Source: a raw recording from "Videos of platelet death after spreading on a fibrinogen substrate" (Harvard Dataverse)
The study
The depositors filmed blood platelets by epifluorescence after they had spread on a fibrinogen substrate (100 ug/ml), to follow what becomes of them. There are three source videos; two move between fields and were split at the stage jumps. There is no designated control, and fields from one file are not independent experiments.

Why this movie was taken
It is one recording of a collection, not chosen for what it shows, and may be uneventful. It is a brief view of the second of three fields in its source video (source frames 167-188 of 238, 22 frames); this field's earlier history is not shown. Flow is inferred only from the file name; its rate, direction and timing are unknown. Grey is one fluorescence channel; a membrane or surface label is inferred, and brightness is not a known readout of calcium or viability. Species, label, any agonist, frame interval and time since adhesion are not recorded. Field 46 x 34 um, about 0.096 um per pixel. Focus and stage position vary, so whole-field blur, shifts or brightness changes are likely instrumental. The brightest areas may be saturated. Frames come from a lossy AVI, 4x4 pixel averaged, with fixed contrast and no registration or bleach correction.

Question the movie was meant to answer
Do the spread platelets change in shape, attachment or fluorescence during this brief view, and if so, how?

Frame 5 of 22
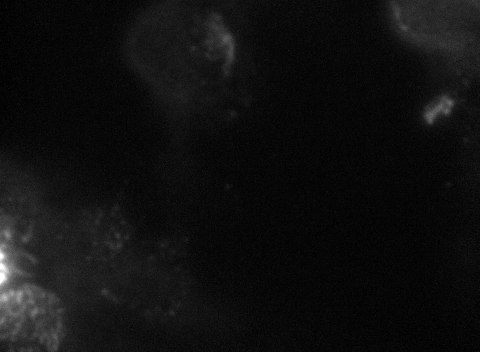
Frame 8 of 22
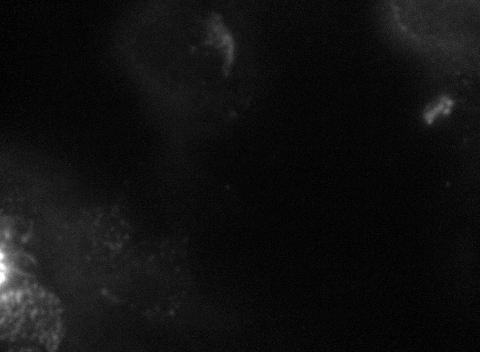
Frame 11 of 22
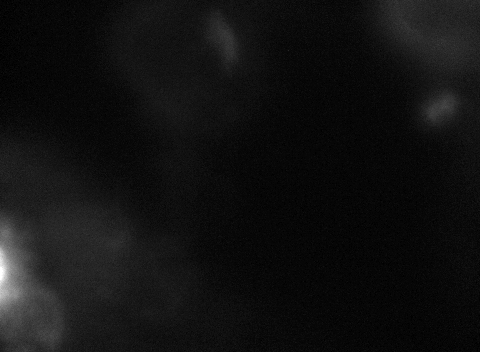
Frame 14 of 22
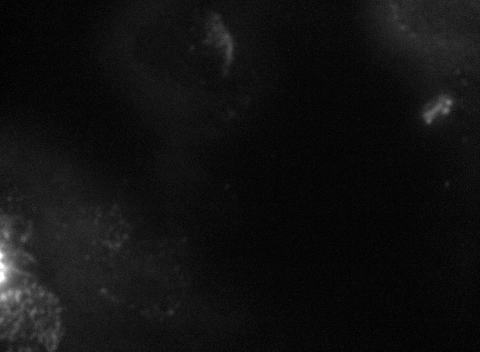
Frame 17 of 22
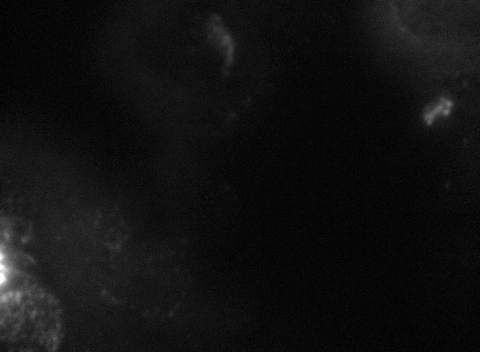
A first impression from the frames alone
A ring of haze widens on all sides of a fixed ridge, unlike a flap hinged at that ridge. Seen: after the lift, haze with a darker interior surrounds the ridge on both sides and grows from roughly 5 to 8 µm in outer radius (notes' estimate), fastest over frames 5-10, while the ridge stays put. A sheet peeled back around a hinge should throw haze mostly to one side. Inference: a balloon or rounded body rising above a residual contact fits better. Known: out-of-focus light can itself form a broadening ring, so the ring's radius may report height and not true cell size.

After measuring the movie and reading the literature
Lifted platelets' haze rings widen, possibly just blur
After platelets suddenly come away from the glass in one film, the blurry ring around one of them widens by about 2.7 micrometres while its attached ridge stays put; two neighbouring cells' hazes widen over the same frames, so the ring may show cells rising out of focus rather than one platelet inflating, but without depth images this cannot be settled.

What cannot be done comes first: the tests that separate a rising cell from a swelling one (z-stack, defocus series, annexin V, flow log) are not possible here, so the cause stays untested.

The platelet is well spread and in focus in frame 4 (64 um2). One frame later most of its membrane has left the focal plane, a bright ridge appears on its right, and broad haze surrounds it. The change is the largest step in the movie and strikes the whole field. Because the frame interval is unknown, 'sudden' means only within one frame.

The reported widening is real in this one isolated platelet. The left half-maximum edge goes from 5.8 to 8.5 um between frames 5 and 22, fastest at first; the edge also moves out below and on the right, beyond the ridge. The top is outside the frame. One-sided growth, as a simple flap would give, is not seen. The ridge moves only with the glass spots, though it fades. When glass spots blur badly at frame 11 and recover, the ring stays on its smooth curve, so focus drift is not driving it.

The balloon inference is undecided. Against it, the crest moves only 0-1.1 um and starts near the old cell rim. What grows is mostly the blurred skirt, while the middle empties from 16.6 to 7.3 grey levels and summed haze changes by under 20%. The hazes of 2 of 2 neighbours also widen over these frames, and field 3 of the same source repeats the sequence in 3 of 3 bodies. A field-wide event that lifts cells, with blur growing as they rise, would explain this (inference, about 60%).

Several measurements speak against that reading. A defocused flat disc does not hollow, nor does the naturally defocused frame 1. Modelled rims drift inward as they rise, yet the observed crest drifts outward, by up to 1.8 um in field 3. No model matched the full outer edge. Travel differs between bodies (2.75, 1.89 and 2.48 um at half maximum) and depends on threshold; the corner's other side moves only 0.3-1.0 um. The high correlation between cells is uninformative, since any saturating curve does as well. A domed or swelling cell, including an osmotic response shared by all, remains possible (about 20-25%).

Two events in one source video are not independent replicates; 3 other opened movies show no such lift. Synchronised ballooning is published for aggregates (PMC5459805), with synchrony ending at the aggregate boundary. The record names no protocol or mechanism, and I found no source paper.

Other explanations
(a) Ballooning, doming or osmotic swelling above a residual contact, about 20-25%. For: growth in all measurable directions; outward crest drift; hollowing; a dome with a rising apex gives a hollow fixed-crest image. Against: a modelled sphere resting on glass has its crest within 2 um of the centre, but here it is at 4-5 um from frame 5; onset is field-wide. A swelling response common to all cells (for example osmotic) would also be field-wide and is not excluded.
(b) Flap hinged at the ridge, about 5-10%. For: ridge off-centre (x about 222 against 184), one-sided streak. Against: haze grows beyond the ridge as well as opposite it.
(c) Stage or focus drift as cause of the growth, under 5%: frame 11 is a built-in test and fails it; naturally defocused frame 1 shows no hollow, rim/interior 0.87 against 0.84-0.86 in focus.
(d) Compact body seen through an aberrated ring-shaped blur, about 5-10%: gives a hollow ring, but its crest should sweep out from small radii.

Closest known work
Nearest opened: PMC5459805 (opened in part), synchronised platelet ballooning in aggregates, spinning-disc confocal with calcium and annexin V. Same: several platelets change together; ballooning on fibrinogen occurs in plasma or with agonists, not in untreated washed platelets. Differs: synchrony there is within, not between, aggregates; no lift-off or haze ring in the passages read. Left as new: only an unexplained field-wide lift with widening haze, with no mechanism.
PMC6012506 (opened in part): AQP1, ballooning, hypotonic swelling of adherent platelets measured by diameter in phase contrast; no detachment in the passages read.
PMC10877441 (opened in part): platelets on fibrinogen under myosin inhibition; ballooning mentioned only in passing.
PMC5514131, PMC7281675 (abstracts only): prostacyclin reversal of spreading under shear; interference imaging of adhesion. Neither abstract describes a widening ring.
PMC5460265 (abstract only): an air bubble disrupting a biofilm, an analogue for a passing front only.

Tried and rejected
Focus drift as cause of ring growth: rejected by the frame 11 refocus event. Lateral drift: under about 2 px in focused frames and shared by ridge and spots. Gaussian blur of frame 4 as a full account: rejected. Equal travel and matched time course as proof of a shared cause: withdrawn after threshold and generic-curve checks. Forward models are geometric only, no lens data; a check output was truncated, so sphere results come from a check. Raw data handling: fixed contrast and 4x4 averaging cannot create a 2.7 um widening in a fixed field (inference); lossy AVI could affect faint skirts; single-frame onset could partly reflect omitted time, since the frame interval is unknown and the excerpt hides earlier history. Saturation is confined to the bright corner: 21-65 pixels in frames 5-22.

